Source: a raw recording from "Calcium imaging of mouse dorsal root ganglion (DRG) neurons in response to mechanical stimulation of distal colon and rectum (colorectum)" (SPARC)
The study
The authors image whole ganglia, ex vivo and still attached to the distal colon and rectum, to characterise how colorectal sensory neurons respond to mechanical and chemical stimuli and where they lie among thoracolumbar and lumbosacral ganglia.

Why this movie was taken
It is one of many routine recordings, not selected for its content and possibly uneventful. It shows the T13 DRG of mouse 20200403 (female, 16 weeks, zymosan group). VGLUT2 sensory neurons express the calcium sensor GCaMP6f (brighter when calcium rises); widefield. The stimulus, read from the file name, is mucosal shear (fluid flow along the colorectal lining); its onset is not recorded. Only a small share of a ganglion's neurons serve the colon. Top: fluorescence as deposited, reduced in size. Bottom: same field, aligned, each spot's rise over baseline relative to its surroundings (black none, white 4%), lightly smoothed; whole-field changes are hidden, and focus shifts, movement or debris can light it up. Rings or crescents during tissue shifts are probably dust on the optics. 175 frames, 0 to 34.8 s, one in 12 of 2100 kept, so brief events can be missed. Scale not recorded; the record's pixel size and frame rate don't fit this file.

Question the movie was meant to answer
Do any neurons in this ganglion change calcium during colorectal mucosal shear, and if so which and when?

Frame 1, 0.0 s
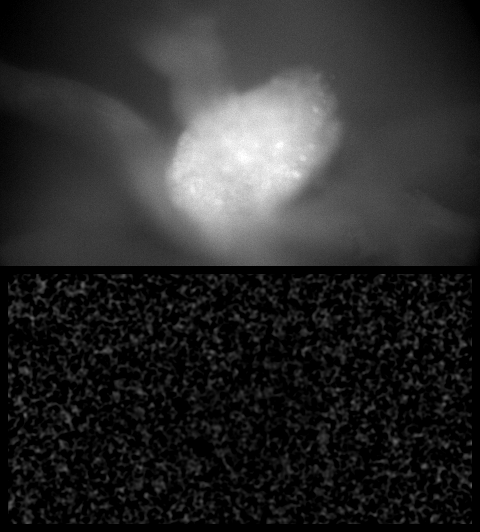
The T13 ganglion houses the cell bodies of sensory neurons, each sending one axon branch to the periphery and another into the spinal cord; the dimmer bands leaving the bright oval are probably its root and spinal nerve, though which is which can't be told here. A few of these neurons reach the colon, at this level mainly through the splanchnic nerves. In colorectal afferents generally, mechanical force at the endings opens cation channels, and the resulting spikes travel to the ganglion, where they also invade the soma and open voltage-gated calcium channels. GCaMP6f reports that entry as a rapid brightening, fading over roughly a second after a short burst. Mucosal shear therefore asks whether any somata here belong to afferents sensing flow along the lining, possibly sensitised if the zymosan caused inflammation or irritation.

At this moment the ganglion appears to be at rest. Its GCaMP glow is broad, with a few brighter, soma-like spots, but brightness alone doesn't mean firing: these cells may express more sensor, lie nearer the surface or hold higher resting calcium. The change map shows only faint mottling, as strong outside the ganglion as within, so no neuron stands out as active. Whether shear has begun is unknown.

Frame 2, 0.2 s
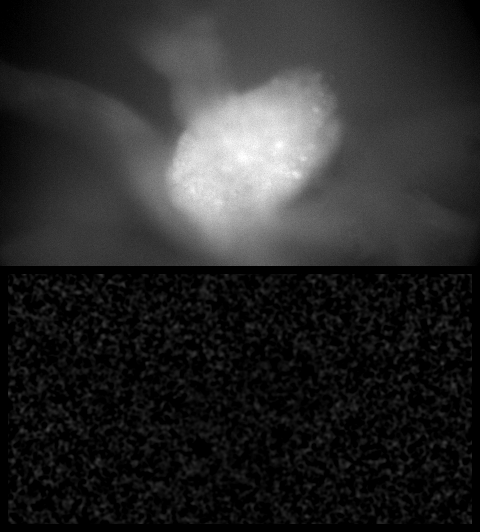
The ganglion's neurons stay quiet over this fifth of a second: no soma raises its calcium above its surroundings, and the brighter, soma-like spots hold the same places and brightness. The faint mottling in the change map has weakened everywhere, outside the ganglion as much as within it, so its fading reflects measurement noise rather than neurons calming down.

The interval is still informative in a small way. GCaMP6f typically rises within tens of milliseconds of a spike burst and takes several tenths of a second or more to decay, so a strong burst in a well-focused neuron would probably have left a soma-sized glow here. Single spikes, deep cells or slight calcium changes could go unseen. With shear onset unknown, this quiet may be a pre-stimulus baseline or a lack of responding afferents among the visible cells.

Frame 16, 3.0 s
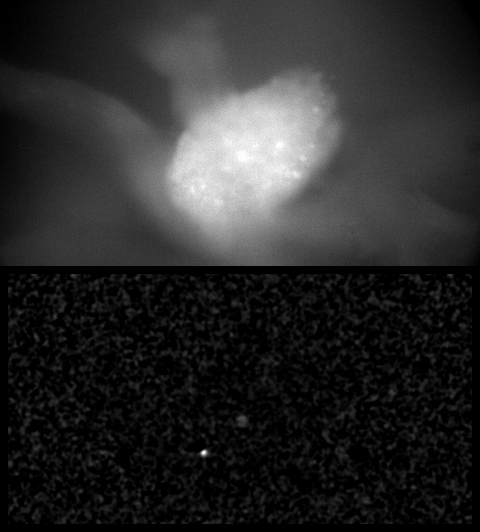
At least one neuron has probably begun firing: a small, sharply confined calcium rise appears among the bright somata near one end of the ganglion between 2.0 and 2.6 s, then strengthens by 3.0 s to about the 4% ceiling of the map. GCaMP6f from a single brief burst would usually peak and start fading within that time, so continued growth suggests repeated spikes whose calcium entry outpaces its clearance. The spot is small and abuts a patch below baseline, so a slight tissue shift remains possible; yet ganglion edges and other bright cells stay dark, favouring a local calcium signal.

By 3.0 s a second, broader and fainter rise coincides with the brightest soma-like spot near the ganglion's centre, perhaps a larger or less well-focused neuron just starting to respond. It needs to persist to count. Starting at different times, the two could be afferents with different thresholds or receptive fields, or spontaneously active cells; without the shear onset, neither can be tied to flow.

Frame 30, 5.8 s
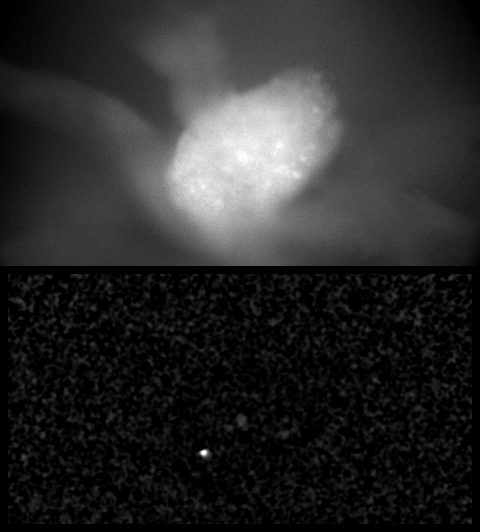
The neuron near the ganglion's end keeps its calcium high: its confined signal holds from 3.0 to 5.8 s and looks slightly broader at the end, with no decay. GCaMP6f would have largely faded over nearly three seconds without fresh calcium entry, so this plateau fits tonic firing, as in a slowly adapting afferent or an ongoing spontaneous discharge. The signal sits at the map's ceiling, so any further rise or rate changes are hidden. Displacement is an unlikely source, because the surrounding somata hold their positions and contrast while this one cell stays bright.

The central soma did not sustain its rise: it faded by 4.0 s and returned faintly from 5.6 s, as intermittent short bursts might. A second weak rise begins at the same moment in a soma toward the ganglion's side. Both are too faint to call firing yet, but a focus change is a poor explanation, since the other bright somata show no matching rise. A shear response remains unproven for any of these cells.

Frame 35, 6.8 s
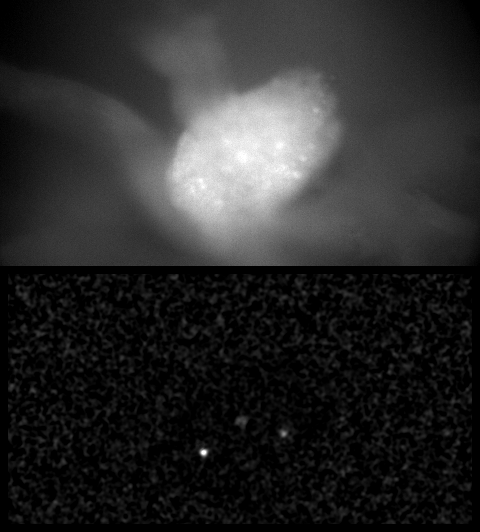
A second neuron has probably started firing: among the bright somata toward the ganglion's side, a faint patch present since about 5.6 s gathers into a soma-sized spot and climbs from about 6.2 s to some 40% of the map's range by 6.8 s. A ramp over some 0.6 s is slower than GCaMP6f's rise to a single burst, so it suggests calcium building up over repeated spikes. The other bright somata keep their contrast while it grows, which speaks against a ganglion-wide focus change.

The neuron near the end stays at the ceiling, consistent with continuing tonic discharge. Directly beside it another soma starts to brighten in the fluorescence as deposited from about 6.4 s, and is distinctly brighter by 6.8 s, though it has barely entered the map; this is probably the start of a calcium rise. The central soma's weak signal dips after 6.4 s without vanishing. Staggered onsets could reflect afferents with different thresholds or independent spontaneous activity; none is yet tied to shear.

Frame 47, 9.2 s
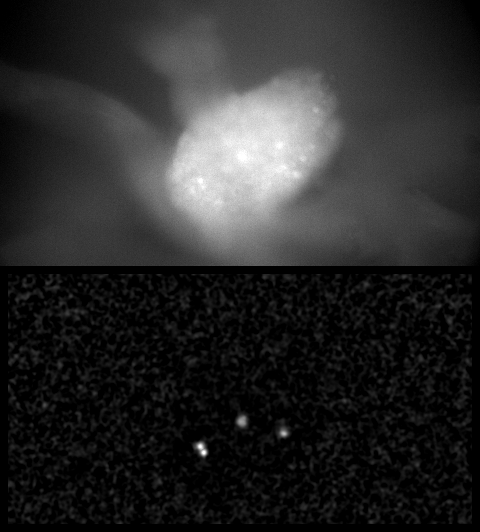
A neuron directly beside the tonically active one near the ganglion's end has probably begun firing. Its calcium is barely detectable in the map at 6.8 s, clear by 7.0–7.2 s and near the ceiling by 7.6–8.0 s, where it stays, as a sustained discharge would produce. The first neuron keeps its own distinct peak, so this looks like a second soma rather than one cell shifting. In mouse colonic inflammation, gap-junction coupling increases between the glia around neighbouring DRG neurons (PMC4602093), but a lag of over four seconds makes independent recruitment at least as plausible.

The central soma also climbs from about 7.6 s into a round, steady signal above half the map's range, which makes firing the better reading of its earlier, weaker signal too. The side neuron stays elevated after a slight dip. With other bright somata still dark, four staggered, persistent rises suggest progressive recruitment, perhaps by an ongoing stimulus such as shear, though its timing remains unknown.

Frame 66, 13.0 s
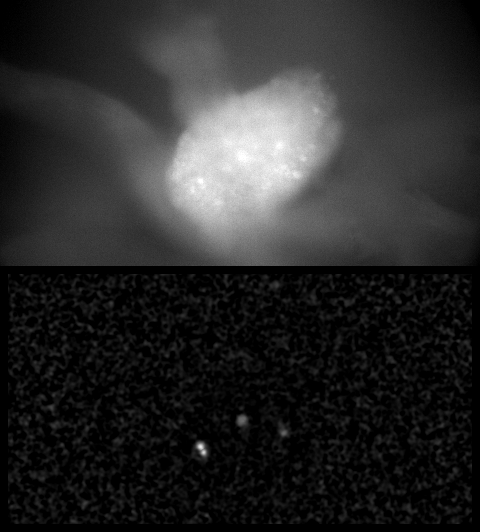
The active neurons now divide into two pairs: the two adjoining cells near the ganglion's end keep their calcium high, while the central and side neurons slowly lose theirs. The central soma slips from above half the map's range to below it by 13.0 s, and the side neuron falls similarly, fading further after 12.4 s. Had either simply stopped firing, GCaMP6f would probably have dropped most of the way within a second or so. A decline over almost four seconds fits a falling spike rate instead, as in adaptation to a maintained stimulus or a spontaneous discharge winding down. The other bright somata keep their contrast, so defocus is unlikely to add much.

In that pair it is the original neuron that loses ground first: it dips around 10.4 s, partly recovers by 11.0 s and dips again from 11.4 to 12.0 s. Its later-recruited partner stays at the ceiling through the first dip and sags only briefly, near 12.2 s, weakly supporting separate firing. No new soma has joined since about 8 s, so recruitment has paused rather than continuing progressively. Shear adaptation remains possible, but without its timing the decline can't be assigned to flow.

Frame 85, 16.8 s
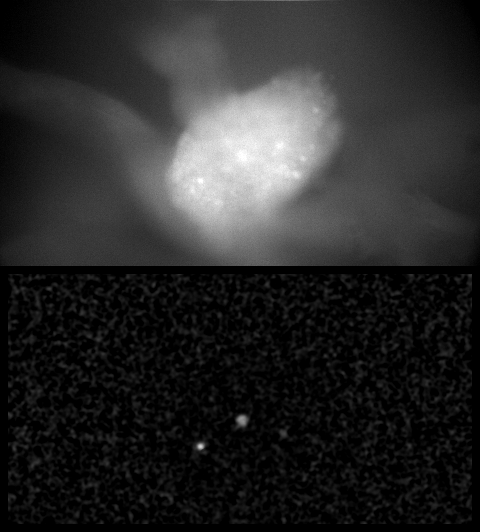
The neuron near the ganglion's end that was active first probably stops firing. Its calcium dips at 13.4 s, recovers by 14.0 s and largely holds through 14.6–14.8 s, then falls steeply to about a quarter of the map's range by 16.2 s and close to background by 16.8 s. That drop, over a second or two, is close to what GCaMP6f clearance would give once spikes cease, unlike the drawn-out declines seen earlier. Its activity has lasted about 14 s. The later-recruited partner beside it stays bright and sharp, weakening only modestly by 16.8 s, so defocus is unlikely and the two somata are not tightly coupled.

The central soma reverses course: its calcium climbs again from about 14.6 s and is well above half the map's range by 16.2 s, so its earlier decline was a fluctuation in firing rather than the steady adaptation or winding-down I suggested. The side neuron sinks to about a fifth of the range by 14.0 s and remains faint. Neurons rising and falling independently fit irregular spontaneous discharge at least as well as one shared shear stimulus, though afferents with separate receptive fields could also differ this way.

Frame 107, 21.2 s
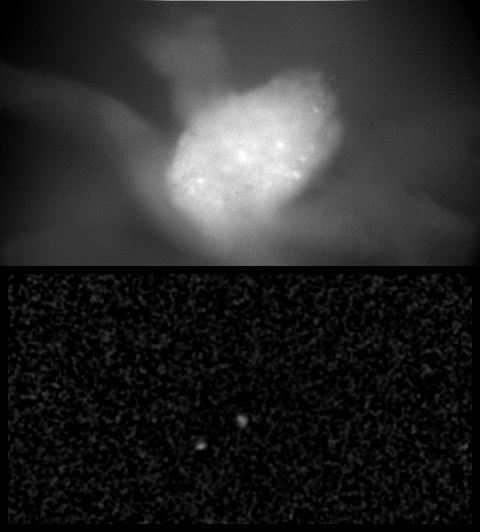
The three neurons still above baseline are all losing calcium, and none has been newly recruited. The later-recruited cell of the end pair stays bright until about 18.2 s, then slips to just under half the map's range by 21.2 s; its fluorescence as deposited falls less steeply, by about a quarter, so the slowing may be milder than the map implies. The central soma holds its renewed rise until about 19.6 s, then declines to some 40% of range, and the side neuron flickers up around 18.0 s before being lost in the background by about 19.6 s. Because GCaMP6f clears within a second or so, the first two are probably still firing, but more slowly.

This shared decline differs from the independent behaviour I described before. It could mean adaptation to, or weakening of, a common stimulus such as shear, or separate discharges winding down together. Neighbouring somata keep their positions and contrast, so focus drift is unlikely to be the main cause, although the end cell's signal looks flattened at 21.2 s. The original end neuron shows no sustained recovery, so its silence has lasted about four seconds.

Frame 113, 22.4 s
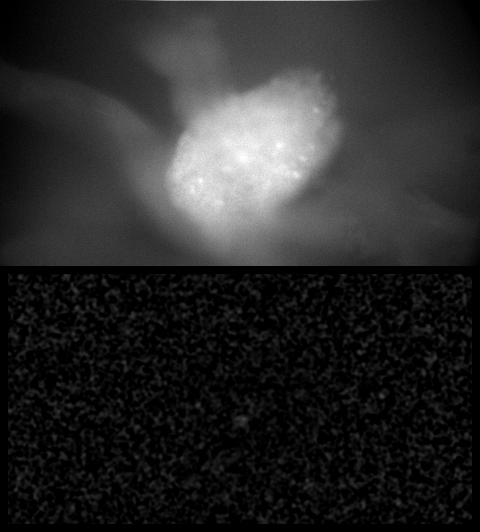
The later-recruited neuron of the end pair, active since about 6.5–7 s, drops its calcium sharply as its firing slows or stops. Its signal recovers slightly at 21.4–21.6 s, then falls to a weak trace in the map by 22.2 s. A drop within roughly 0.6 s is compatible with GCaMP6f clearance once spikes cease, but the fall is incomplete: at 22.4 s its fluorescence as deposited still holds about half its earlier rise, a remainder the map largely hides because a cell active for so long raises its own baseline. A residual calcium load after some 15 s of activity, or sparse continuing spikes, would leave such a remainder. The central soma fades over the same interval, but more gradually, keeping only a weak, diffuse trace at 22.4 s.

Near-simultaneous loss in two separate neurons strengthens the case for a shared cause over independent discharges winding down. The end of shear is one candidate. A tissue or focus shift is less likely, since the other bright somata keep their positions and contrast. The original end neuron had already fallen silent about six seconds earlier, so any shared cause reached only the cells still active. Without stimulus timing, this cannot be called an off-response.

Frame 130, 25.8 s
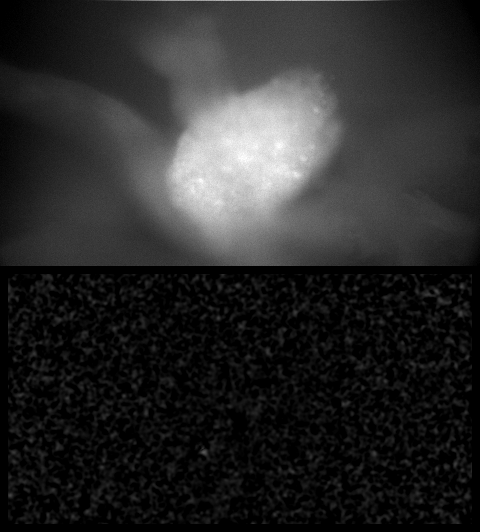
The previously active neurons return to quiet, and then the original end neuron begins to stir. The central soma's residual calcium is barely visible at 23.0 s and gone by about 24.4 s, a slow tail that outlasts simple GCaMP6f clearance, perhaps from a few last spikes or slow calcium removal. The later-recruited cell of the pair leaves the map by 23.0 s, and its fluorescence as deposited is back near its pre-activity level by 24–25 s. With the side neuron also silent, this makes a real pause in firing likely rather than a brief lull.

From about 25.0–25.2 s a small rise appears at the site of the neuron that was active first, silent for some eight seconds, and strengthens to about 30% of the map's range by 25.8 s. Its growth over several frames in that exact place makes resumed firing the best reading, though it is still weak and sits beside a below-baseline patch. The central region also drops below baseline as its soma dims, which may reflect a baseline raised by its long activity as much as a true fall in calcium. The end of shear remains possible, but untimed.

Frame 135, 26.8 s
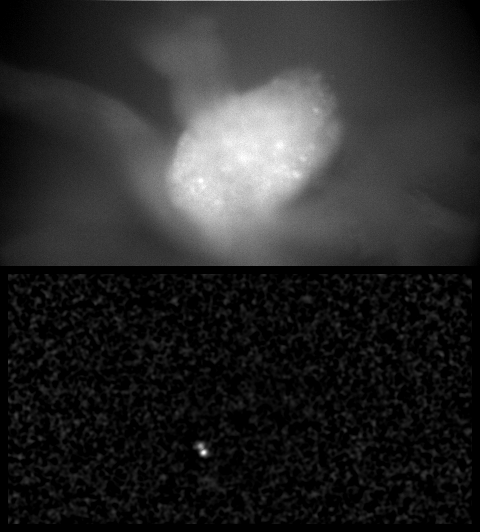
The same two adjoining somata near the ganglion's end have resumed firing. The original neuron leads again after some eight seconds of silence: its weak spot at 25.8 s grows steadily to near the map's ceiling by 26.6–26.8 s. The later-recruited neighbour, quiet for about three seconds, emerges around 26.0–26.2 s and reaches somewhat over half range. A climb over most of a second or more again suggests calcium building up over repeated spikes. Its growth in place makes displacement a weaker explanation for that first spot than I allowed.

The two now start within a second of each other, whereas their first onsets were over four seconds apart. A shared input, such as renewed force on neighbouring receptive fields, or transient coupling could explain this, as could chance. The central and side neurons stay silent, so any drive is selective. The smaller somata around the pair look slightly softer as it returns, but by far too little to produce two separate peaks at the earlier sites. Shear remains untimed.

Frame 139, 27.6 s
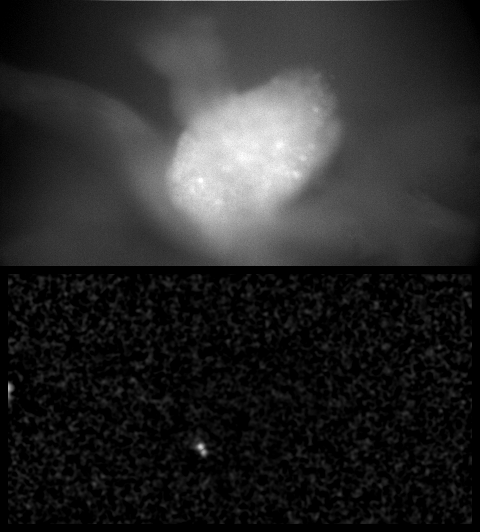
The two adjoining neurons near the ganglion's end both remain active, but their calcium moves in opposite directions. The cell that resumed first falls from near the map's ceiling to a little over half range by 27.6 s. Its neighbour climbs from somewhat over half range to become the brighter of the two, overtaking it between 27.2 and 27.4 s. A partial drop over about 0.6 s fits slower spiking or the start of clearance after an initial burst, while the neighbour's rise implies that calcium entry still outpaces removal.

This divergence weakens the shared drive or tight coupling I considered for their near-joint restart, although afferents adapting at different rates could share a stimulus. A uniform focus change would tend to move both signals together, but a slight sideways shift could trade brightness between them. The central and side neurons stay silent. The new glow at the field's edge lies outside the ganglion, so it is not a soma. Nothing yet ties the pair to shear.

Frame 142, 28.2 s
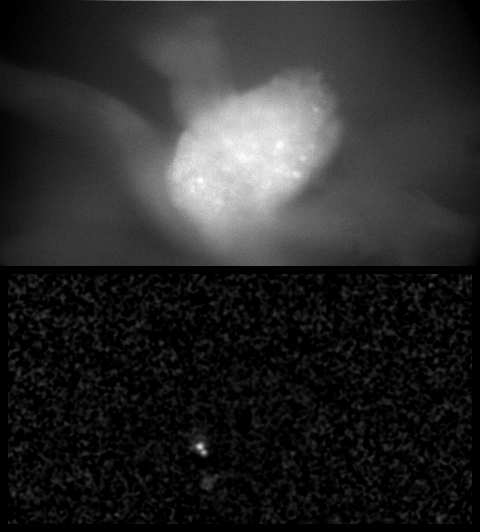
The two adjoining neurons near the ganglion's end keep firing, but their balance changes little now. The cell that overtook its partner stays near the map's ceiling through 28.2 s, while the one that resumed first eases only slightly, to around half range. Its calcium has therefore not followed the full decay GCaMP6f would show after one initial burst; slower, continuing spiking is more likely than silence.

A broader, faint rise gathers from 27.8 s at the ganglion's margin beyond the pair and persists at 28.2 s. It could be a deep, out-of-focus neuron beginning to fire, but its diffuse shape and place at the tissue edge fit a small shift equally well. The small somata near it look softer, and the central soma's area drops below baseline, both favouring a focus or tilt change, so I don't count it as recruitment. The side neuron remains silent, and nothing yet dates this activity to shear.

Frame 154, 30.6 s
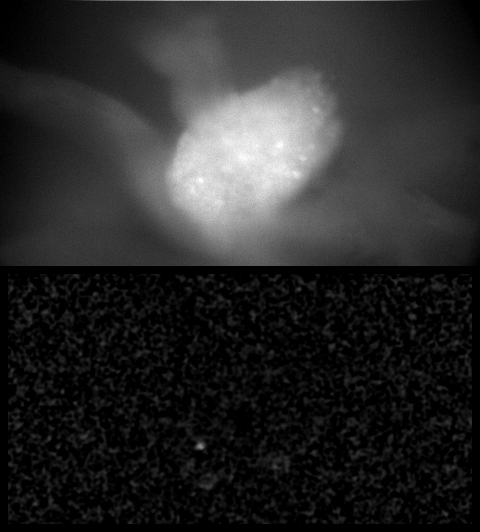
The original end neuron, which resumed first, winds down and has probably stopped firing, while its later-recruited partner loses calcium more slowly. Both still hold strong calcium at 28.6 s, then decline through 29.4 s. The first-resumed cell shrinks to a weak remnant by about 30.2 s and is lost by 30.6 s, while its partner keeps a distinct signal at about half the map's range, with its fluorescence as deposited only slightly reduced. A decline spread over about two seconds is slower than GCaMP6f clearance after an abrupt stop, so falling spike rates are more likely, as in adaptation or a fading spontaneous discharge. As in the earlier active period, the neuron that started first also falls silent first, and its neighbour outlasts it, which argues against tight coupling.

The diffuse patch at the margin weakens by 28.8–29.4 s and regains strength, joined from about 30.0 s by another near the ganglion's side. Neither forms a soma-sized peak, so neither counts as recruitment. Other bright somata keep their contrast, so tilt or defocus is unlikely to explain the pair's decline. A link to shear remains unproven.

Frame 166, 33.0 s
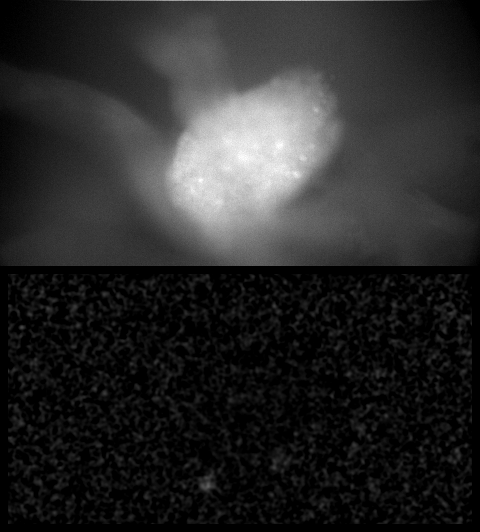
The last active cell of the adjoining pair near the ganglion's end, the later-recruited one, lowers its calcium markedly but probably does not return to rest. Its signal in the map weakens by 31.4 s but holds through 31.8 s, falls to about a quarter of the range at 32.2 s and is lost by 32.6 s. That fall, within about 0.8 s, could follow a stop in firing, yet its fluorescence as deposited settles at about half of its peak rise by 33.0 s, whereas during the pause near 24–25 s it came back to its starting level. A lower, continuing spike rate or slowly cleared calcium would leave this remainder; the map's baseline, raised by the cell's long activity, hides it. Its partner, the original neuron, stays silent. Other somata keep their contrast, so a large focus change is unlikely.

The margin patch beyond the pair becomes more compact from about 31.0 s and persists, reaching perhaps a third of the map's range by 33.0 s. I had not counted it because it lacked a soma-like shape; a deep neuron starting to fire is now more plausible, but its ragged outline at the tissue edge keeps this unsettled. The side patch stays weak and diffuse. None of these changes can be timed to shear.

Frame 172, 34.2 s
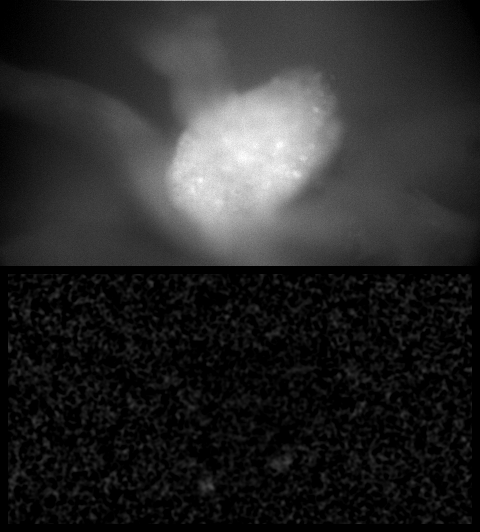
No neuron clearly starts or resumes firing over this interval. The original end neuron and the central and side neurons stay quiet. The later-recruited cell of the end pair is absent from the map, but its fluorescence as deposited still holds at about half of its peak rise, so it may be firing slowly or clearing calcium slowly rather than fully at rest. The patch at the margin beyond the pair holds about a third of the map's range through 34.0 s, then looks slightly weaker and more ragged at 34.2 s. After several seconds it still lacks the rise to a sharp, soma-sized peak that the pair showed, so a deep neuron firing slowly remains possible but is no better supported than before.

The side patch dims around 33.2–33.4 s, then returns broader and elongated along the ganglion's edge by 34.2 s. It does not gather over one soma, so it gives no clear evidence of calcium entry into a particular cell; a local tilt or scattered light from deeper cells could produce it. Across the recording, then, a few neurons probably changed calcium, intermittently and in different patterns, but with no stimulus timing none can be identified as a shear-responsive colorectal afferent.

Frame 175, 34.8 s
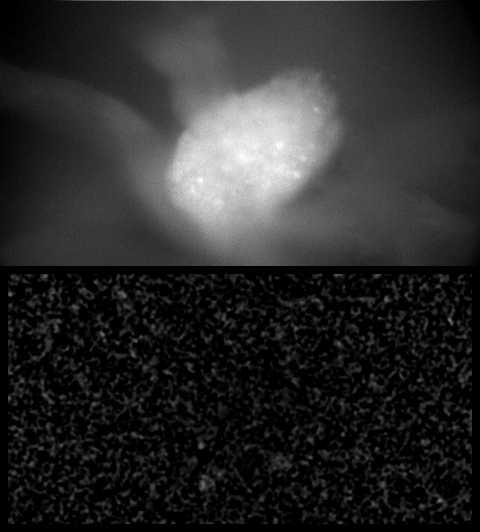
The later-recruited neuron of the end pair probably begins to resume in these last 0.6 s. A small calcium-like spot at its exact site grows from a trace at 34.2–34.4 s to about a third of the map's range at 34.8 s. Its fluorescence as deposited had never returned to rest after the previous active spell, so this looks more like a firing rate rising again than a start from silence. The original neuron beside it shows nothing; if the spot is real, the neighbour is for once acting without its partner leading. Caution is needed, because mottling strengthens across the whole field in the final frame, inside and outside the ganglion, and the spot abuts a below-baseline patch.

The margin patch persists at about a third of the map's range but becomes uneven, and the side patch stays weak and diffuse; neither develops the compact peak of a well-focused active soma. The recording ends before a sustained climb, such as the one that confirmed the pair's return after 25.8 s, could test this resumption. The overall answer is unchanged: intermittent activity in a few neurons is likely, but a response to shear is unproven.

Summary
T13 sensory neurons carry signals from peripheral endings to the spinal cord. Spikes invading the soma admit calcium, which GCaMP6f reports. Most visible neurons showed no distinct change. Four soma-sized sites probably became active in turn: one near the ganglion's end (from about 2.0 s), a side neuron (faintly from 5.6 s), a cell adjoining the first (6.5–7 s) and a central soma (intermittent from about 2.8 s, clearly from 7.6 s). Their elevations outlasted the usual GCaMP6f response to a brief burst, suggesting repeated firing, although the uncertain frame rate weakens this argument: at the 100 frames per second reported for a closely similar preparation (PMC6513768), the whole recording would last about 21 s. The original end cell fell silent first, by about 16–17 s, and the side neuron was lost by about 19.6 s. The adjoining cell dropped sharply at 22 s and was back near rest by 24–25 s; the central trace vanished by about 24.4 s. The end pair resumed from about 25 s, the original cell again leading. That cell faded by 30.6 s; its neighbour left the map by 32.6 s but kept about half its peak rise in the deposited fluorescence, and a small spot at its site at 34.8 s may be renewed firing. Diffuse edge patches remain unresolved.

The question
The movie answers this partly. Two adjoining neurons near the ganglion's end very probably changed calcium: each formed its own peak, rose and fell at different times, and returned at the same place. The central and side somata probably did too. Focus and movement are poor explanations for all four, since the ganglion barely shifts and the other bright somata keep their contrast without comparable rises. Whether shear caused any of this is not answered: stimulus onset and offset are unknown, no control period is identified, and nothing shows that these cells innervate the colon. Two recordings of the same ganglion and focal layer, probably during distension, show the end pair silent, while the central site lights strongly in one of them.

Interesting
1. The end neurons were active together twice in the same order: the original cell led both times, by over four seconds and then under one second, and stopped first both times, by about six and at least two seconds. This could mean neighbouring receptive fields with different thresholds and adaptation, variable glial coupling or chance. Confidence: moderate to high for the pattern, low for cause. Repeated timed stimuli and a gap-junction blocker would test it.

2. Each end neuron held its calcium up for about 14–15 s, paused (about eight seconds in the original cell, about three in its neighbour), then resumed. Their silence in the two distension recordings argues against constant discharge and would suit shear-sensitive mucosal afferents, but those are generally silent at rest and fire only a brief burst to light mucosal stroking (PMC6288476), so such long activity would need maintained flow, sensitisation, perhaps by zymosan, or another source. Confidence: moderate to high for sustained activity, low for class or zymosan. Timed shear, no-shear trials and vehicle-treated mice would help.

3. The central soma fluctuated here and probably the same cell rose strongly in one distension recording but not in another. It could be responsive to both stimuli or intermittently spontaneous; in mice, muscular-mucosal afferents that sense both are reported in the pelvic but not the splanchnic pathway (PMC6288476), which makes a simple dual response at T13 less expected. Confidence: moderate for the cell match, low for its class. Interleaved, timed shear and distension on one focal plane would separate these.

